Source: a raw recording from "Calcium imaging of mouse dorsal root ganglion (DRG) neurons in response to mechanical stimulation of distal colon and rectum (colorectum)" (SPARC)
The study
The authors remove mouse colorectum with its spinal nerves and T12 to S1 DRGs still attached, keep them in warm Krebs solution, stimulate the colorectum mechanically and then chemically, and image whole ganglia to find which neurons respond and where they lie.

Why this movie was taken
It is one of many recordings collected to survey responses across ganglia, mice and stimuli; it was not chosen for what it shows. It films the T12 ganglion of a male mouse, 20.7 weeks, zymosan group. VGLUT2 sensory neurons express GCaMP6f (brighter when calcium rises). The stimulus, read from the file name, is mucosal shear (fluid flow along the colorectal lining); onset times are not recorded. Only a small share of the neurons serve the colon. Top: widefield fluorescence, reduced in size. Bottom: the same field aligned, showing each spot's rise over baseline relative to its surroundings (black none, white 4%), lightly smoothed; it hides field-wide changes, and focus shifts, movement, debris or dust can light it up. 175 frames, 0 to 34.8 s, one in 12 of 2100 kept, so brief events can be missed. Scale unknown; the record's pixel size and frame rate do not fit this file, so timing is uncertain.

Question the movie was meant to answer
Do any neurons in this ganglion change calcium during the shear recording, and if so which, when and for how long?

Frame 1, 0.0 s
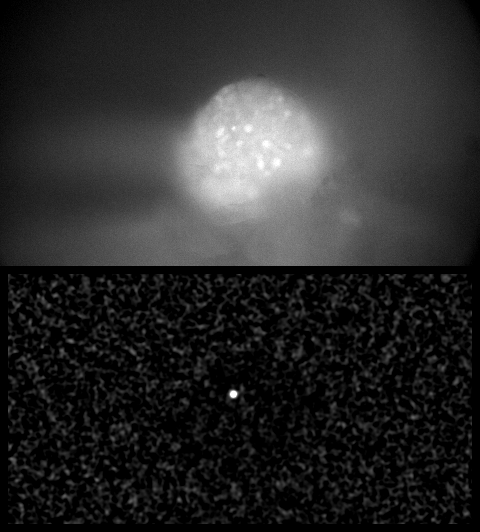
The T12 ganglion is a cluster of sensory cell bodies. Each neuron's single axon splits, with one branch running to the periphery and the other toward the spinal cord. In colonic afferents, flow along the mucosa can deform the endings and open mechanically gated channels. Spikes then travel up the nerve and, where they invade the soma, open voltage-gated calcium channels, so GCaMP6f brightens within a fraction of a second; after one spike in a DRG soma it usually returns to baseline within 1 to 2 s (PMC6513768). The experiment asks which of these VGLUT2 neurons shear recruits. Few are expected: splanchnic colonic afferents lie in T10 to L1 (PMC6288476), but tracing from the mouse distal colon labels only scattered cells at T10 to T12 (PMC11263295). Zymosan is used to inflame the colon and can sensitise its afferents, but one recording cannot show that effect.

Most of the ganglion is at baseline now. Scattered somata stand out in the raw image, yet almost none exceeds its own baseline, so their brightness probably reflects reporter level, resting calcium or depth. One spot among them is already elevated, about a quarter brighter than the tissue around it. It is only about 60% as wide as the focused somata, so it could be a small neuron or a narrow process. Debris is unlikely, because in a distension recording of this ganglion the same point rises and falls repeatedly, as an excitable cell would.

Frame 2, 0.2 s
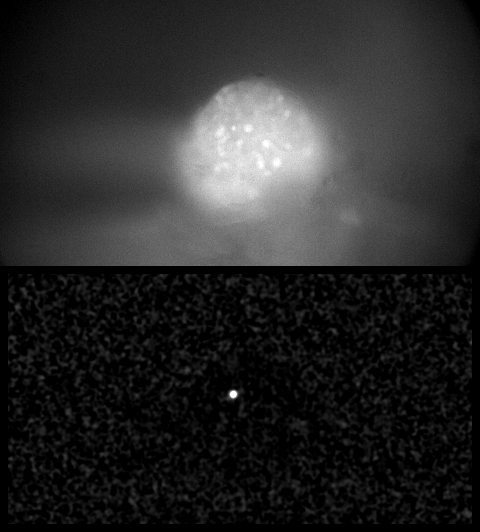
The one elevated spot stays elevated in the same place, and no other neuron in the ganglion clearly rises above its baseline. An unchanged signal is what we would expect over about 0.2 s, because calcium in a sensory soma is buffered and then pumped out or taken up into stores, usually over a second or more, and GCaMP6f adds its own lag. Continued firing could also hold calcium up. The map is saturated at this spot, but the raw signal there is also level, so no early decline is hidden.

The neighbouring somata, including the bright ones in the raw image, remain quiet, so there is no sign of wider recruitment. With the shear onset not recorded, this activity cannot yet be tied to the stimulus.

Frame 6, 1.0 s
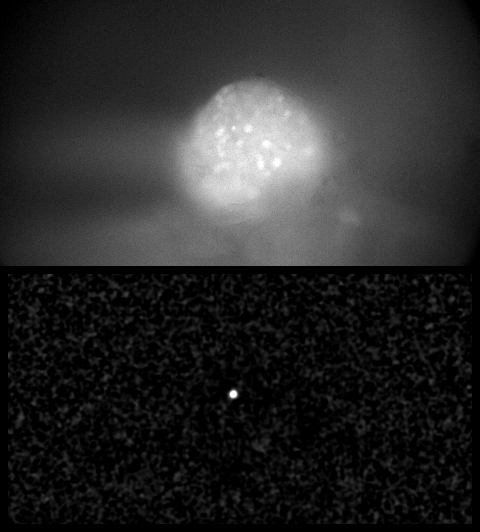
The elevated spot is still unchanged after about 1 s, and here the raw signal, which is not saturated, is level too. The cell is therefore sustaining its calcium, probably by firing repeatedly so that entry keeps pace with pumping and uptake into stores; a single spike should have started to fade by now. Its source stays a sharp point, narrower than the neighbouring somata, as a small soma or a process would be.

Elsewhere, a faint, diffuse patch has appeared beside the closely paired bright somata and recurs in the same place from about 0.6 s. It is only about 0.7% in the raw signal, but that is about twice the largest fluctuation at comparable sites in the ganglion, and the tissue is not moving. A weak calcium rise in one neuron, perhaps blurred by overlying tissue, is therefore the likelier reading, though it stays a weak candidate. The other neurons show no clear rise.

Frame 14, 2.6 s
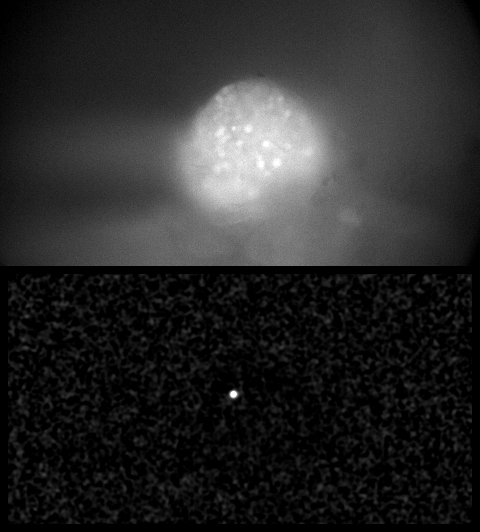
The active point is beginning to lose calcium: its raw signal, level for the first second or so, has slipped by about a tenth at 2.6 s while the saturated map still looks unchanged. The cell probably fires a little less than before, so that pumps and stores start to win. A single-spike transient should have been over by now, so this still implies a preceding burst or ongoing discharge.

The weak patch beside the paired bright somata fades more gradually, still faintly present near 1.8 to 2.2 s and lost in the map by 2.6 s. A neuron that fired briefly and then cleared its calcium would look like this. The ganglion keeps the same position and the somata the same sharpness throughout, so a focus shift does not explain it, but at well under 1% it remains a weak candidate. No other neuron is recruited.

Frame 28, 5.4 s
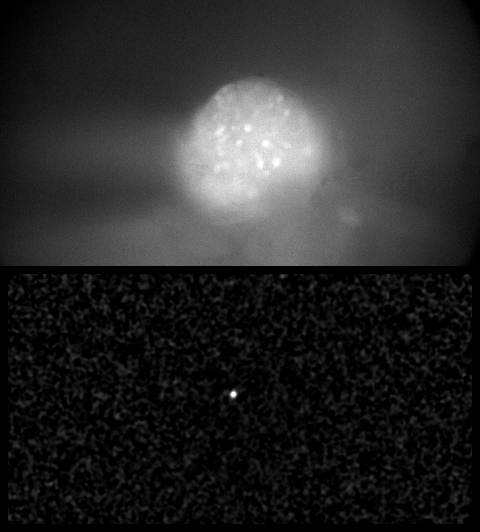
The one elevated source is now clearly fading in place, which is how a neuron would look as calcium entry slows and its pumps and stores catch up. Between 2.6 and 5.4 s its saturated core shrinks without moving, and in the raw signal it falls from about 90% to about 60% of its starting height. Its width does not change as it dims, so it is not sinking out of focus, and a level start followed by a faster fall is not the steady exponential of bleaching.

The fall is slow for a single-spike transient. It would better fit a neuron clearing a large calcium load after a burst, or still firing at a lower rate. The source is narrower than the somata, so whether it is a small soma or a process remains open.

No other neuron rises above baseline, and the diffuse patch has not returned, so shear recruitment is not evident.

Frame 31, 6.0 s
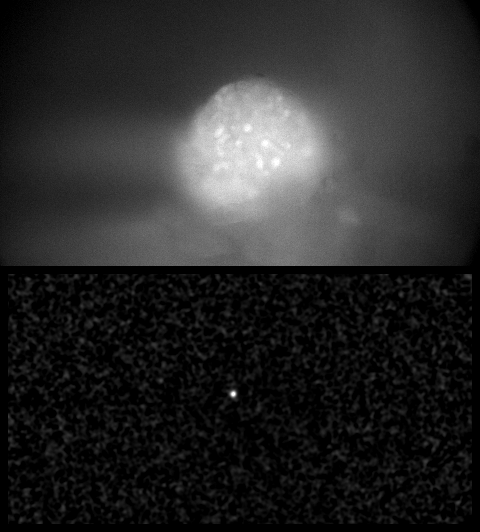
The one elevated source keeps fading in place, consistent with a neuron still clearing calcium faster than it enters. By 6.0 s its raw signal is down to about half its starting height, with no new rise that would signal another burst of spikes.

The ganglion itself has just been nudged sideways: from about 5.3 s it shifts by roughly an eighth of a soma's width and has nearly settled by 6.0 s. The fading point is carried along with the somata, so it belongs to the tissue. The somata stay as sharp as before, so this is lateral movement and not a loss of focus. The nudge probably marks the start of flow pulling on the attached nerve, because a second shear recording of this ganglion shows the same shift at nearly the same time, and its distension recordings show four shifts of about 5 s each, as four pressure steps would give. If so, this cell was active before flow began.

The other neurons stay at baseline, including the bright ones. The start of flow has not visibly recruited any of them.

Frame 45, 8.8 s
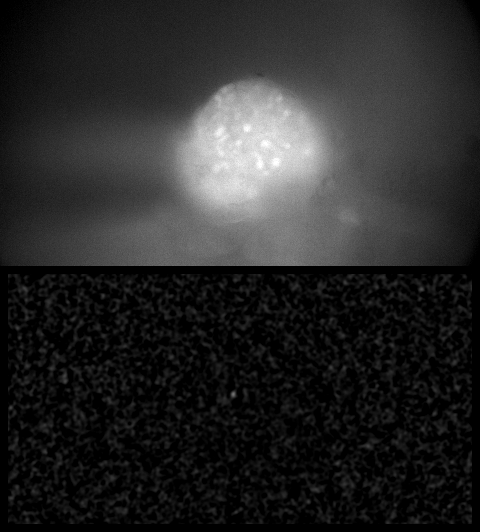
The one elevated source has nearly returned to its baseline, as a neuron would if its pumps and stores had removed most of a large calcium load and little new calcium was entering. Its signal drops out of saturation by about 6.6 to 7.0 s, is weak by 8.4 s, and at 8.8 s keeps less than a fifth of its starting height. The small differences among the last frames are within the noise, so they do not indicate renewed firing.

The ganglion has held its new position since about 6.2 s and the somata are no softer, so movement does not explain this continued dimming, and the source keeps the same narrow width as it fades. A decline over several seconds is long for GCaMP6f after one spike, so a burst or tapering discharge fits better. If the earlier shift marked the start of flow, the cell is falling silent during flow and is not being driven by it.

No other neuron joins in, so shear recruitment remains unseen.

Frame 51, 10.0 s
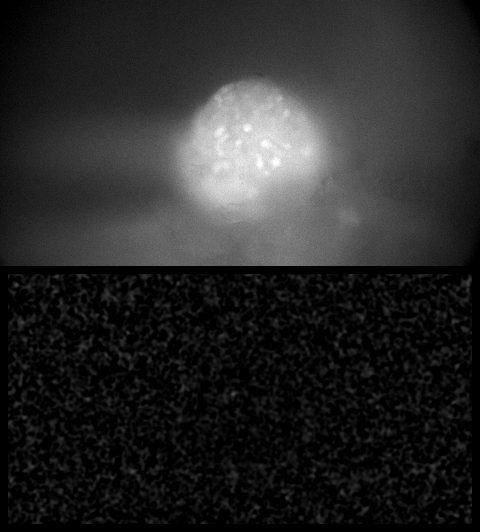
The one elevated source has now all but reached baseline. Its pumps and stores have cleared nearly all the extra calcium, and it has stopped firing or fires too little to show. Its signal weakens in place from 8.8 s and by 10.0 s keeps about a tenth of its starting height, with no fresh rise on the way. The neighbouring somata stay sharp and still, so loss of focus is not the cause.

Because the source was already elevated at the first frame, its activity lasted at least about 10 s, and its onset precedes the movie. It also precedes the tissue shift that probably marks the start of flow, so spontaneous firing, or a response to something earlier, is more likely than a response to this shear.

No other neuron rises. The whole ganglion is now quiet, so any later shear response should stand out clearly.

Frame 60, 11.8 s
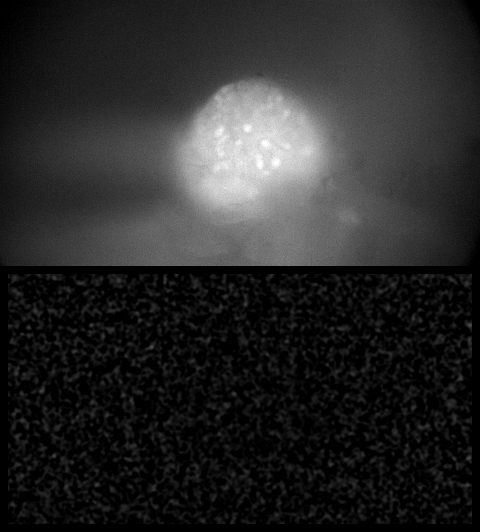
The ganglion stays quiet over this interval, with no neuron showing a calcium rise that outlasts the frame-to-frame flicker. The earlier elevated source leaves only a faint trace in the same place at 11.8 s, slightly weaker than at 10.0 s and close to the noise. Its calcium is settling back to rest without another burst.

The bright somata keep their raw brightness and show no rise over baseline, so they are not visibly responding. If the tissue shift at about 5.3 s marked the start of flow, shear has now lasted over 6 s without recruiting a detectable neuron. In other work colonic mucosal afferents are silent at rest and answer light stroking with a brief burst (PMC6288476); strong bursts should have shown here. A single spike, or activity in a deep soma blurred by overlying tissue, could still go unseen.

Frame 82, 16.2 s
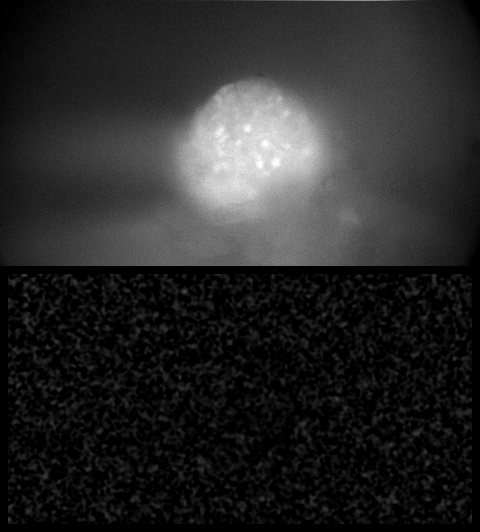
The ganglion remains at rest: no neuron raises its calcium above the flicker between 11.8 and 16.2 s. The trace left by the earlier source sinks into the noise by about 13 s, so that cell has finished clearing its calcium load and has not fired another detectable burst.

The ganglion holds the position it took up at about 6 s, and its somata keep their sharpness, so this silence is not a matter of lost focus. The maintained displacement fits flow that is still running. Strong, sustained firing in a well-focused soma should show, and none does. About 10 s of probable shear have therefore driven no neuron here strongly enough to detect, though weak or brief responses could be missed.

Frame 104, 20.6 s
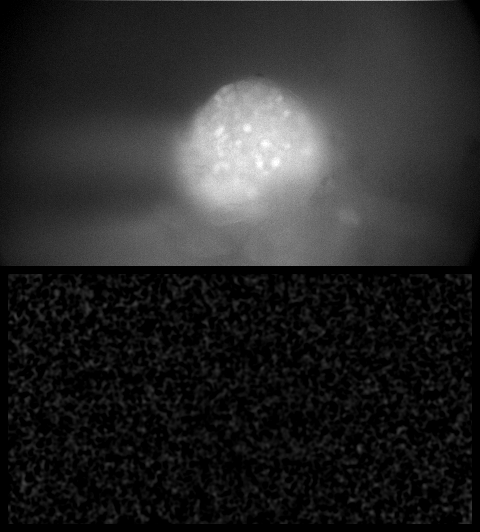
The ganglion is mostly at rest from 16.2 to 20.6 s, but one neuron beside the closely paired bright somata probably fires weakly near the end. Its area brightens from about 19.0 s, reaches about 1% in the raw signal near 19.8 s and has dropped to roughly 0.6% by 20.6 s. That is about twice the largest fluctuation at comparable sites, it lasts several frames, and it lies where the weak patch appeared in the first two seconds. A few spikes in one neuron, or slow low-rate firing, would fit; the ganglion does not move and its focus does not change, so a shift is unlikely.

The point source active at the start does not reactivate, and the bright somata keep their brightness. If flow has been running since about 5.3 s, this rise comes some 14 s after it began. With the weak episode before flow at the same place, that makes spontaneous activity at least as likely as a shear response.

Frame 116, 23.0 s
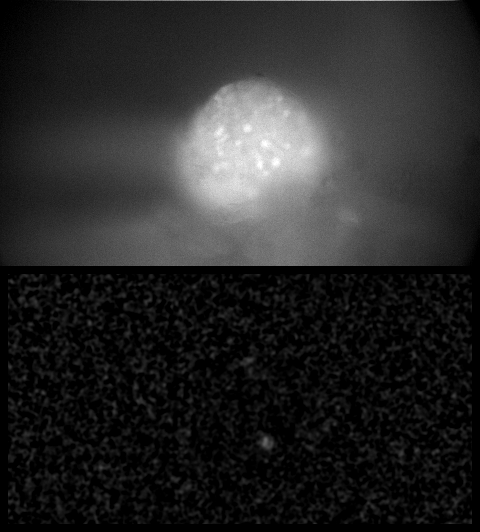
The neuron beside the closely paired bright somata is firing again and more strongly, because calcium is now climbing in the same rounded area that brightened weakly near 19.8 s. The rise is faint at 22.2 s, clear by 22.6 s and about 2% at 23.0 s. GCaMP6f should reach its peak within a small fraction of a second after one spike, so a climb over about a second would better fit repeated spikes whose calcium entry outpaces clearance. The area is clearly wider than the focused bright somata, so the cell is either larger or lies deeper and is blurred, which would also dilute its signal. The tissue is still and in focus, so movement does not explain the rise.

A second, smaller patch nearer the ganglion's upper edge begins at almost the same time, at about 22 s, and reaches roughly 0.7%. No other site rises as much. Afferent neurons are not known to drive one another by synapses within the ganglion, so a near-simultaneous start hints at a shared drive, but could be coincidence.

Recruitment is sparse. If flow began at about 5.3 s, both rises come some 17 s later, so they are not a prompt response to flow onset.

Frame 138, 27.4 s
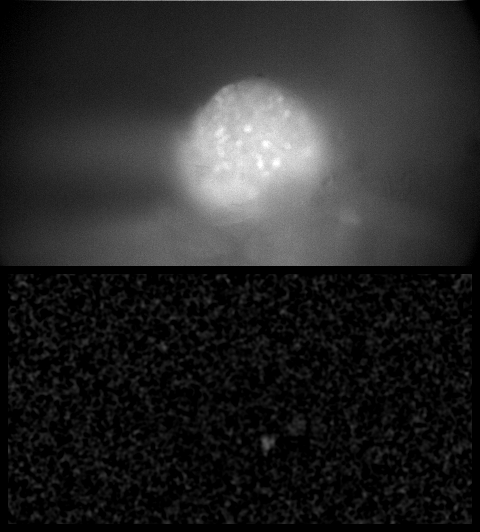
The neuron beside the paired bright somata keeps firing, because its calcium stays raised in the same place from 23.0 to 27.4 s, on a plateau near 2%. A single-spike transient should be gone in 1 to 2 s, so calcium entry must be repeatedly offsetting pumping and uptake into stores. Such a plateau would suit sustained discharge, whether driven by shear or spontaneous. The ganglion holds still until about 27.0 s and its somata keep their sharpness, so a focus shift does not account for it.

The fainter patch near the upper edge also persists, at about 0.4 to 0.7% until about 27.0 s, and is lost by 27.4 s. It remains weak, but having begun almost together with the other rise and lasted about 5 s, it is a reasonable second neuron.

From about 27.0 s the ganglion slides back toward its original position, which probably marks the end of flow. A broad, weak patch toward the flank appears only while the tissue moves, so it is more likely a movement effect than a third neuron.

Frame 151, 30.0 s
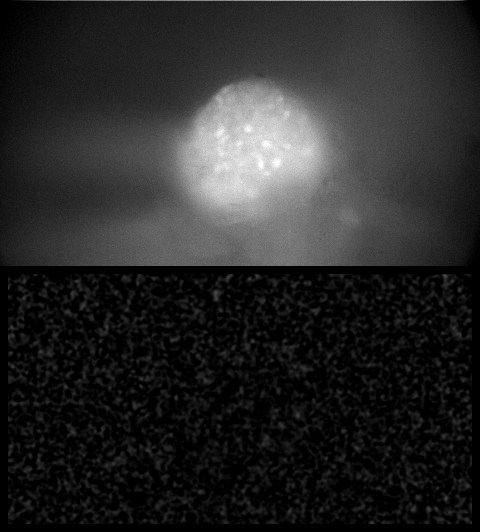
The neuron beside the paired bright somata has slowed or stopped firing, letting its pumps and stores bring calcium back toward rest. Its signal is still near 1.7% at 27.8 s, weakens in place to about 1% by 28.8 s and remains near 0.9% at 30.0 s, hard to see in the map but still above the background fluctuation. A decline over several seconds is longer than one spike would leave and suits clearance of a large load, perhaps with tapering discharge.

The fall begins within about a second of the ganglion's return toward its first position, which is nearly complete by about 28 s. If that return marks the end of flow, the neuron quietens as shear stops, as a driven afferent would; adaptation or the end of a spontaneous discharge would look the same. The fade continues after the tissue has settled and the somata keep their sharpness, so movement alone does not explain it.

The upper-edge patch stays at baseline. The flank patch is lost by 28.2 s, reappears briefly near 29.4 to 29.6 s and is gone by 30.0 s, too fleeting to count as a recruited neuron.

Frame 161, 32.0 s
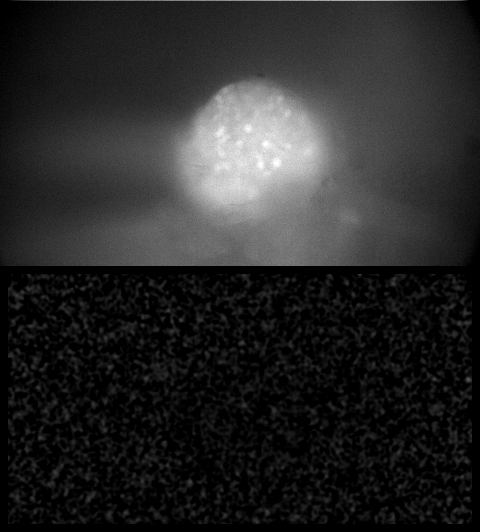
The neuron beside the paired bright somata is finishing its recovery. Its signal can no longer be followed by eye in the map, but averaged over several frames it is still about 0.6 to 0.7% above its earlier rest near 30.6 to 31.2 s and only slightly lower near 31.8 s, as expected while pumps and stores remove the last of a large calcium load. No new burst interrupts it. Its main episode, from about 22 s, has thus lasted roughly 10 s including the tail.

The ganglion is still and its somata are as sharp as before, so the signal is fading without any change of focus. The flank patch and the upper-edge patch do not return. A faint patch at 32.0 s lies beyond the ganglion's edge, where no soma is seen, and is probably noise. If flow ended near 27.2 s, no neuron shows a fresh discharge in the seconds after it.

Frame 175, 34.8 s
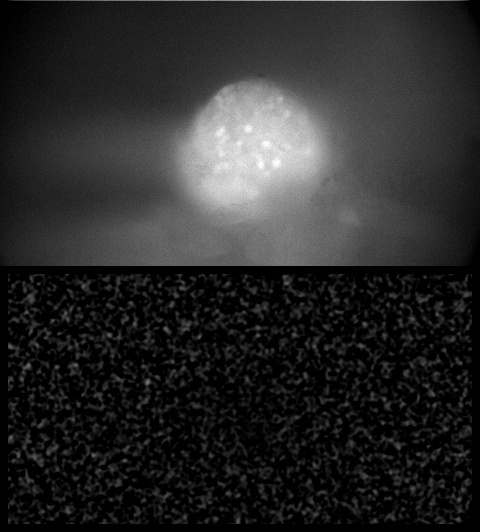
The ganglion ends the recording close to rest, with no neuron starting a new calcium rise between 32.0 and 34.8 s. The flicker strengthens in the last frame, but as much in the dark field as over the somata, so it is noise, probably because smoothing has fewer frames to average at the end, and not a late burst of firing.

The neuron beside the paired bright somata stays near its baseline. The ganglion is back in its original position, the one it held before about 5.3 s, and its focus has not changed, so the earlier rise did not come from a focal change that has since reversed.

That neuron, raised mainly from about 22 to 30 s, is the best candidate for activity during probable flow. The upper-edge patch, from about 22 to 27 s, is a weaker one. The early point is an active cell but began before the movie. If the two tissue shifts mark flow from about 5.3 to 27.2 s, the late pair began well into flow and quietened as it ended, which is suggestive but not proof of a shear response. Any detectable recruitment was sparse, which would fit T12 supplying few distal colonic afferents, but brief or deep activity may have been missed.

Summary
Each DRG neuron has one axon that splits toward the periphery and the spinal cord. Shear can open mechanically gated channels in colonic endings, and spikes that invade the soma let in calcium, which brightens GCaMP6f until pumps and stores clear it. Here almost the whole T12 ganglion stayed at baseline. One point-like source was about a quarter brighter than its surroundings at 0.0 s, held level for about a second, then faded in place, to half by about 6 s and into the noise by about 13 s. It kept its width and moved with the tissue, and the same point fires repeatedly in a distension recording of this ganglion, so it is an active cell or process and not debris. A neuron beside the paired bright somata brightened weakly (under 1%) at about 0.6 to 2.2 s and again (about 1%) near 19.8 s, then rose strongly from about 22 s to a plateau near 2%, held until about 27.8 s and declined over about 4 s. A fainter site near the upper edge rose at about 22 s and was lost by 27.4 s. Focus stayed steady throughout, but the ganglion was displaced sideways from about 5.3 to 27.2 s, probably by the flow.

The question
Yes, a few neurons changed calcium. The clearest during probable flow is the one beside the paired bright somata: mainly about 22 to 30 s, with a tail to about 32 s, seen clearly at 23.0 s and absent at 11.8 s. The point source was already active at 0.0 s and lasted at least 10 s. The upper-edge site, about 22 to 27 s, is a weaker third candidate. Flow times are not recorded, but the sideways displacement suggests flow from about 5.3 to 27.2 s: the other shear recording of this ganglion shows one similar shift, and both distension recordings show four shifts of about 5 s. On that timing the point source was active before flow and not driven by it. The two late rises began some 17 s into flow and fell as it ended, so a shear response is possible but unproven. No other neuron showed a sustained rise; brief, deep or field-wide changes could be missed.

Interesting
1. The two late rises started almost together and began to end within about a second of the probable end of flow. This could be a delayed shared drive from the colorectum, such as a contraction, or coincidence; the weak early episode at one site argues that it can also fire without flow. Neither site responded in the same-plane distension recording, as a mucosal afferent would behave (PMC6513768), but neither responded in the other shear recording at a different focal setting. Confidence is moderate that they are neurons, low that shear drove them. Repeated shear with logged onsets and a pressure trace would test it.

2. The early point is narrower than the focused somata, about 60% of their width, and hard to see once quiet. In the distension recording its rises do not follow the probable steps, one of them coming before the first. It could be a small-diameter neuron or a process with spontaneous slow discharge. Confidence that it is a living, active element is high, that it serves the colon low. A z-stack, colonic nerve stimulation and retrograde tracer from the colon would identify it.

3. The brightest somata were not the active ones. The active sites lay beside brighter neurons that stayed at baseline, so raw brightness may reflect reporter level or resting calcium. I am fairly confident of the observation, not its cause. Ratiometric imaging, or saturating GCaMP with ionomycin, would separate the two.

